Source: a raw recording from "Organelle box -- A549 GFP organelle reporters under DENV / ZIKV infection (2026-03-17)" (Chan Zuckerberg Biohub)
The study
Live A549 human lung adenocarcinoma cells, each well carrying one GFP-tagged organelle marker, were imaged in 3D every 6 h on a spinning-disk confocal under dengue virus, Zika virus or no virus (two control wells). The collection allows organelles and cell form to be compared across conditions.

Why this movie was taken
It is one of 9 dengue fields with the ACTB marker, all from well C3; fields may overlap and are not independent replicates. It was not chosen for what it shows. Left: GFP-tagged ACTB (actin cytoskeleton), a maximum projection that may not span the cells' whole depth, shown with gamma 0.7 and fixed contrast; the brightest parts can saturate. Right: label-free phase reconstructed from brightfield, one plane. Five frames, at 0, 6, 12, 18 and 24 h after the first; filming began a few hours after virus was added, at an unstated dose. Scale 0.353 µm per pixel. No channel reports which cells are infected. Cells can move, divide or detach unseen between frames. Bleaching, drift and focus are uncorrected.

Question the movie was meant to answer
Do the actin signal, cell shape, cell number or phase texture change over 24 h in a dengue-exposed well, and if so, in which cells and when?

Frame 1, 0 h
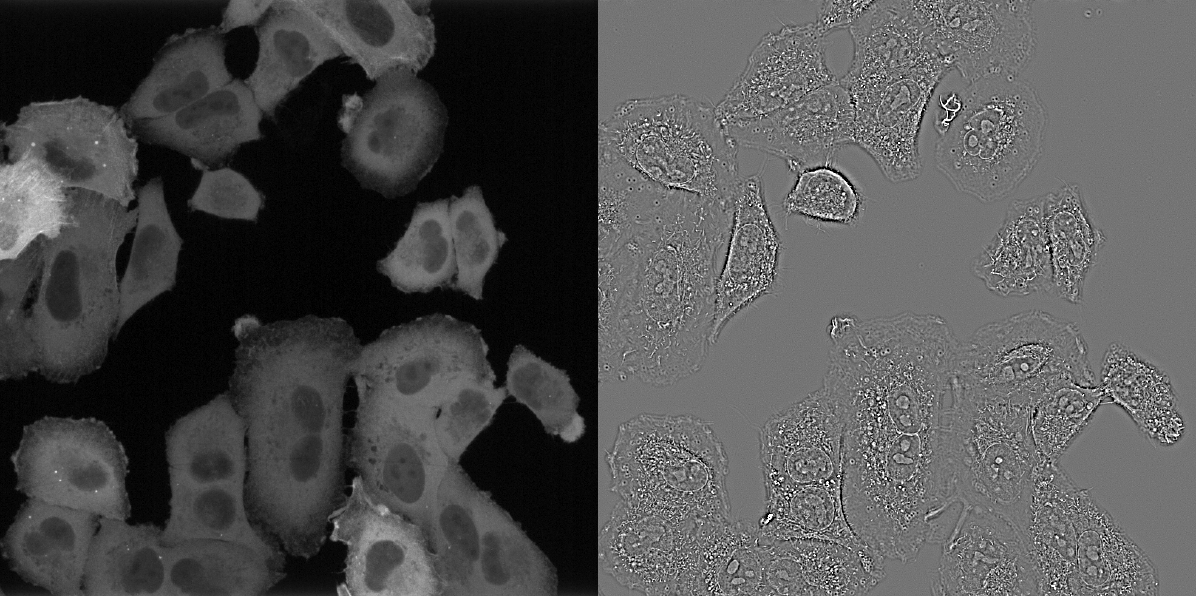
These A549 lung epithelial cells are spread on the substrate as small islands with open space between them, and they look mostly healthy a few hours after dengue virus was added. Each cell cycles β-actin between soluble monomers and filaments, which push out lamellae, support the cortex and brace cell-cell contacts. GFP-ACTB reports both pools, so the smooth cytoplasmic haze around darker nuclei is probably largely monomer, while the brighter ruffled margins and short edge spikes suggest filament-rich cortex. Few thick stress fibres stand out. Reporter level varies: two cells are far brighter than their neighbours, through more tagged actin or greater thickness, while a cell with a clear nucleus and granular body on the gap side of the upper island has almost no signal. Absence of ACTB signal therefore does not always mean bare substrate.

Broad cells have thin lamellae around a granular, organelle-rich centre with clear nucleoli in phase, and several contain two or lobed nuclei. A compact, high-contrast cell near the upper island is less spread, perhaps attaching, rounding or stressed. Bright knobs beside a few cells could be blebs, ruffles or attached debris.

In other work, dengue enters by endocytosis and replicates on remodelled ER membranes over roughly a day or more. The experiment asks whether actin, adhesion or survival change over that time. Nothing here identifies infected cells, and this frame, already after exposure, is not an uninfected baseline.

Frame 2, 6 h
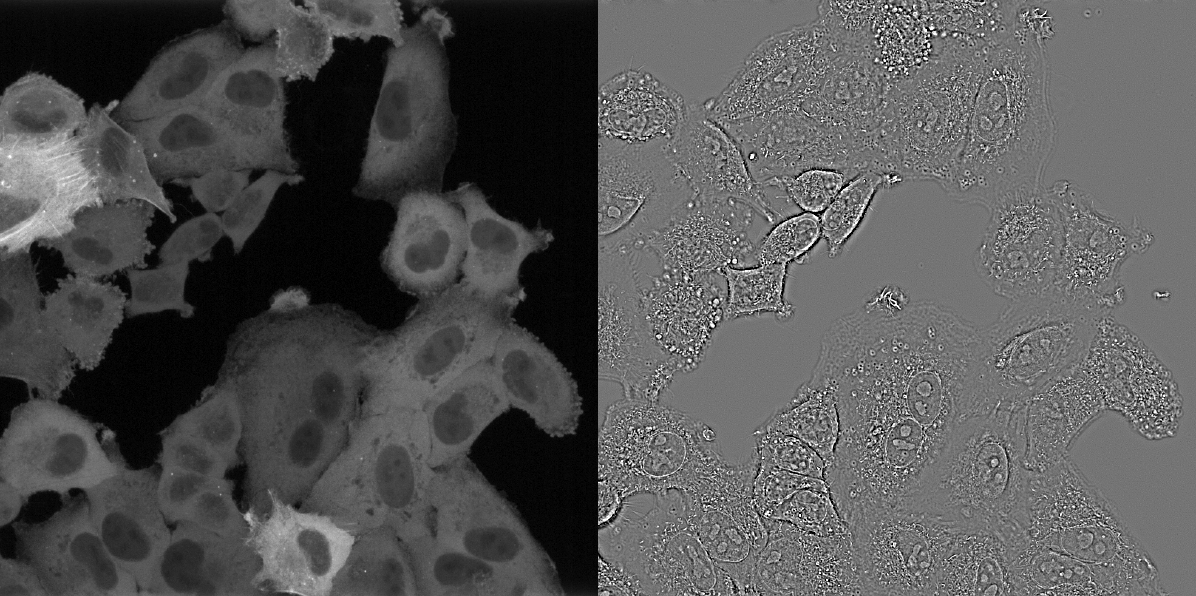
The A549 cells remain adherent and motile, closing gaps and probably dividing; cell-free substrate falls from about a third to a quarter of the field. Where one compact and one spindle-shaped cell sat at the edge of the open space, a chain of four small, smooth, thick cells now lies. Two divisions would explain this, although migration could too, since mitosis was not caught. If these are the descendants, the compact cell was viable rather than failing. A cluster of four small cells beside the large binucleate cell, where two nuclei lay before, likewise suggests division. On the right, a cell that had only a narrow contact with its island has merged broadly with it. The nearly ACTB-negative cell has spread across to the formerly round cell, joining the upper island in phase although the ACTB signal still shows a gap there.

The brightest ACTB cell, at the left and now more fully in view, shows parallel bundles, probably contractile stress fibres. Below it, two cells have scalloped, knobby margins and coarse phase granules where one broad cell was prominent, consistent with edge retraction, blebbing or daughters re-spreading after a missed division. A cell in the upper island is packed with vesicle-like bodies. These could be early stress or infection effects, but also ordinary A549 variation. There is no widespread rounding or cell loss, and ACTB shows no uniform shift.

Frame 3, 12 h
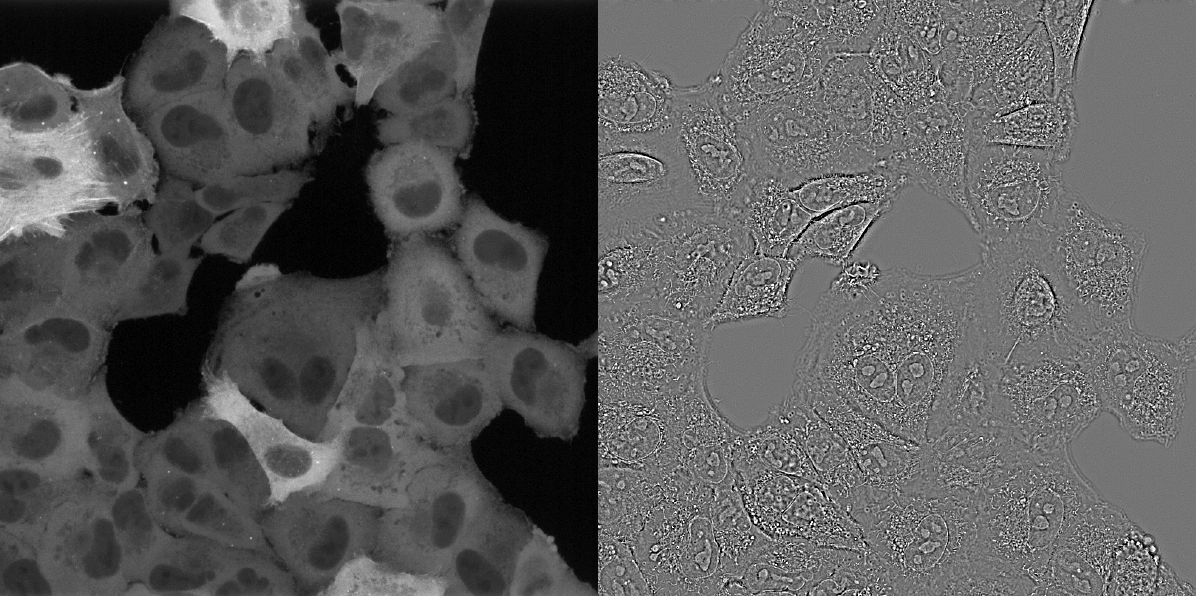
The A549 cells keep moving and spreading, and the islands have largely joined into a sheet. Cell-free substrate is down to nearly a sixth of the field, in smaller gaps edged mostly by smooth, concave cell margins. Such edges suggest contractile cortical actin under tension, though no distinct ACTB cable is resolved. In phase the nearly ACTB-negative cell forms the upper edge of the central gap, which is therefore smaller than ACTB alone suggests. The lower of the two bright ACTB cells seen from the start has elongated and pushed between the binucleate cell and the small-cell cluster, its fringed, probably filament-rich front reaching the gap. The binucleate cell's paired nuclei have turned side by side, perhaps as it is squeezed and reshaped. The cluster's cells have flattened, with larger nuclear profiles, as expected if they were recent daughters. Two nuclei now lie in the pale cell beside the binucleate one, which may mean another division.

The very bright area at the left is a broad fan of parallel bundles holding two nuclear profiles, so it may be a binucleate cell or two overlapping cells. The scalloped margins beneath it have given way to spread, joined edges, so the earlier retraction or blebbing was probably reversible rather than a step toward death. More strongly ACTB-positive cells appear at the field's top and bottom edges, more likely arrivals than induced expression. Overall growth and adhesion continue, with no clear cytopathic effect.

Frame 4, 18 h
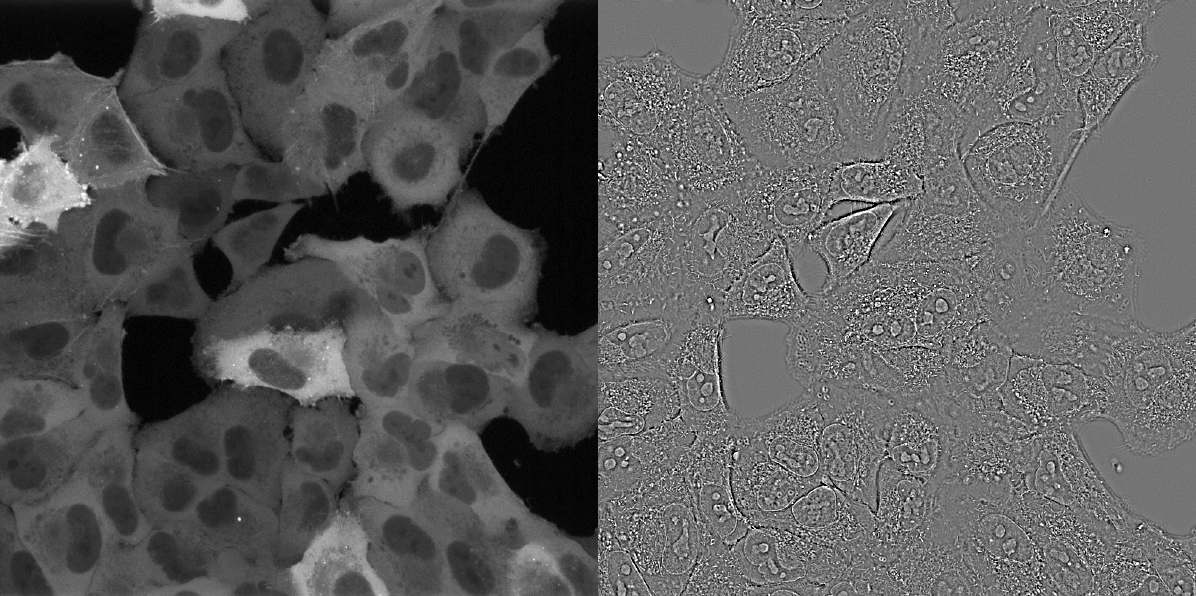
The A549 cells are still crowding and closing the open space, now only about a tenth of the field. The central gap is almost covered, partly by the nearly ACTB-negative cell, whose nucleus has moved about 25 µm into it since 12 h. Much of the dark central area in ACTB is therefore this cell, with neighbours' spiky edges reaching over it; truly bare substrate remains as a smaller opening to the left and narrow slits. The lower bright ACTB cell has shifted and broadened across the binucleate cell, whose ACTB profile is now a flatter band with nuclei partly masked in the projection. In phase both of its nuclei remain clear, which favours overlap rather than fusion.

In the bright area on the left, where a broad fan held two nuclear profiles, a compact, spiky cell with bright puncta now lies above a second bright edge that still carries parallel bundles. One cell may have contracted while another kept its fibres, or two overlapping or dividing cells may have moved apart. Retraction during migration or stress could contribute; the neighbour stays spread. A taut strand bridges the upper-right island and the cell below, probably a retraction fibre or a stretched edge.

Several nuclei are lobed or clustered, but some were already like this at 0 h, so this is weak evidence of infection. Spread cells persist without widespread loss or a uniform ACTB change, so no clear cytopathic effect is visible.

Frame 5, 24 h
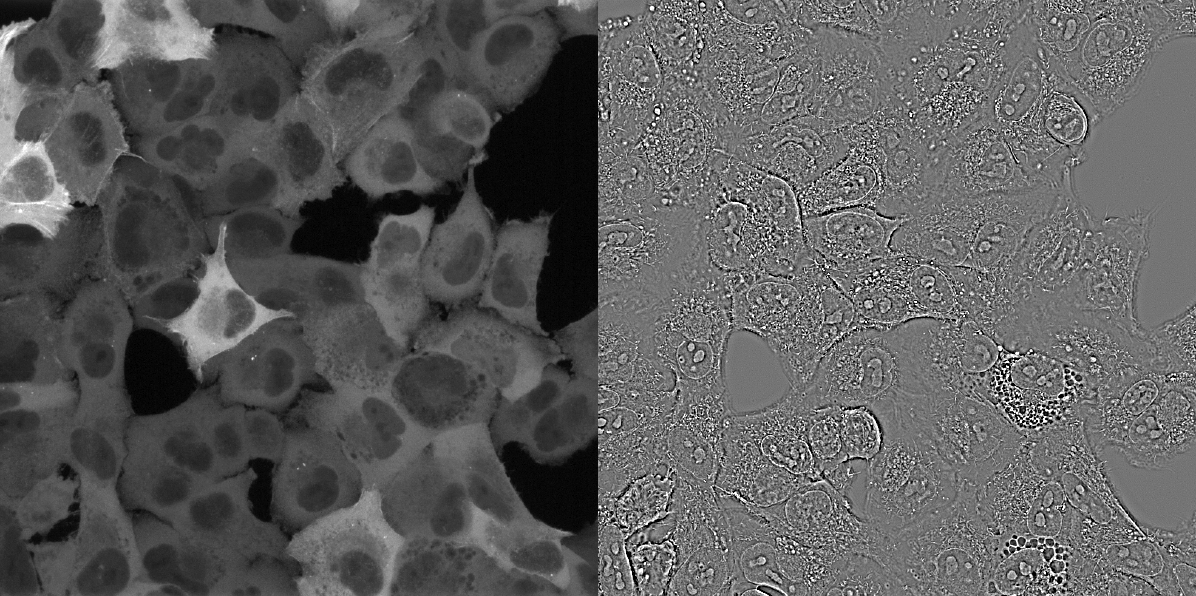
Two A549 cells now carry dense clusters of large vacuoles around their nuclei, the most distinctive change so far. In phase the vacuoles, mostly about 1-3 µm across, are darker than the cytoplasm while granules and nucleoli are brighter, so their contents are probably watery rather than lipid-rich. Matching ACTB-poor spots show that they exclude cytoplasmic actin. Swollen ER, endosomes or lysosomes could produce this. In other work dengue can induce vacuoles thought to come from the ER [PMC5342458], whereas its replication vesicles are only 80-150 nm wide [PMC4926180]; these vacuoles are not themselves replication sites, and stress or endolysosomal swelling remains possible. A cell near the first had small ACTB-poor spots at 18 h, perhaps an earlier stage.

The lower bright ACTB cell has drawn in to a compact star with tapering arms beside the small remaining left opening, probably because its lamellae retracted while adhesions held at the tips. The compact bright cell on the left stays compact but has lost most of its puncta; a straight bundle marks its lower boundary, and filaments fan out in the bright edge beneath, again perhaps a second cell. Its neighbour has swapped much of a taut bundled edge for a ragged one.

The ACTB-negative cell still occupies the dark central patch, and bare substrate is only about 7% of the field. Two cells at the lower left have shrunk from their neighbours with coarse, rough texture, and a few others are small and thick, which could be retraction, division or stress. Most cells remain spread, without mass detachment or a uniform ACTB shift.

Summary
These A549 cells spread, migrate and probably divide by cycling β-actin between monomers and filaments. GFP-ACTB reports both pools: a smooth cytoplasmic haze that is probably largely monomer, and brighter ruffles, spikes and bundles rich in filaments. At 0 h the cells formed separate islands. By 6 h small, thick cells, possibly recent daughters, sat at the open space, and two nearby cells had scalloped edges. By 12 h those edges had spread again and the islands had largely joined. By 18 h a nearly ACTB-negative cell, visible in phase, had moved about 25 µm into the central gap, so the dark patch left in ACTB there is mostly cell. By 24 h the cells formed a crowded, still imperfect sheet, with bare substrate down from about 34% to 7%. One ACTB-bright cell travelled across the binucleate cell and then drew in to a star; a bright area on the left went from a broad fan to a compact cell above a bundled edge, which may be two cells. Dense vacuole clusters stood out in two cells only at 24 h. In other work dengue remodels ER membranes, but infection was not visible here.

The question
Partly. Cell number in the field rises, roughly doubling by visible nuclei (about 30 to 60) from 0 to 24 h, although division and immigration cannot be separated. Shape changes in many cells as islands merge (0-18 h), with reversible retraction in a few. Typical ACTB brightness within labelled cells stays flat, as in three uninfected fields, which also fill in over the same time; bundles and puncta vary in individual cells. Phase texture changes most clearly at 24 h, when two cells hold foamy vacuoles matched by ACTB-poor spots. Similar vacuolated cells appear at 24 h in two other fields of this dengue well, and none were recognised in the three uninfected fields at 18 or 24 h. This fits a virus effect but is a handful of cells from one dengue well, whose fields may overlap, so it does not show cause. Mass rounding or detachment does not appear. An infection marker and replicate wells are needed.

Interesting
1. Two cells have dense perinuclear vacuoles at 24 h while most neighbours do not. They were not foamy 6 h earlier. This could be swollen ER, which dengue is thought to cause in other cells [PMC5342458], or endolysosomes under stress. The vacuolation is clear, its cause unknown. Staining for dengue NS3 or dsRNA with ER and LAMP1 markers, and scoring every control and dengue field blind, would test it.

2. The ACTB-bright cells make some of the largest shape changes, and one overlaps the binucleate cell at 18 h. High tagged-actin expression might alter contractility or contact inhibition, or bright cells may simply be easier to follow; the nearly ACTB-negative cell also moves far, which favours the second. Confidence is low. Frequent imaging across expression levels, with a membrane marker and myosin inhibition, would separate these.

3. Binucleate cells and lobed or clustered nuclei recur from 0 h to 24 h, and in the uninfected fields too. Failed cytokinesis or chromosome missegregation could produce them, and their presence early and without virus argues against a purely viral effect. The nuclear shapes are fairly clear, but projection can overlap neighbouring nuclei. Following H2B-labelled nuclei through mitosis, with and without virus, would test their origin.

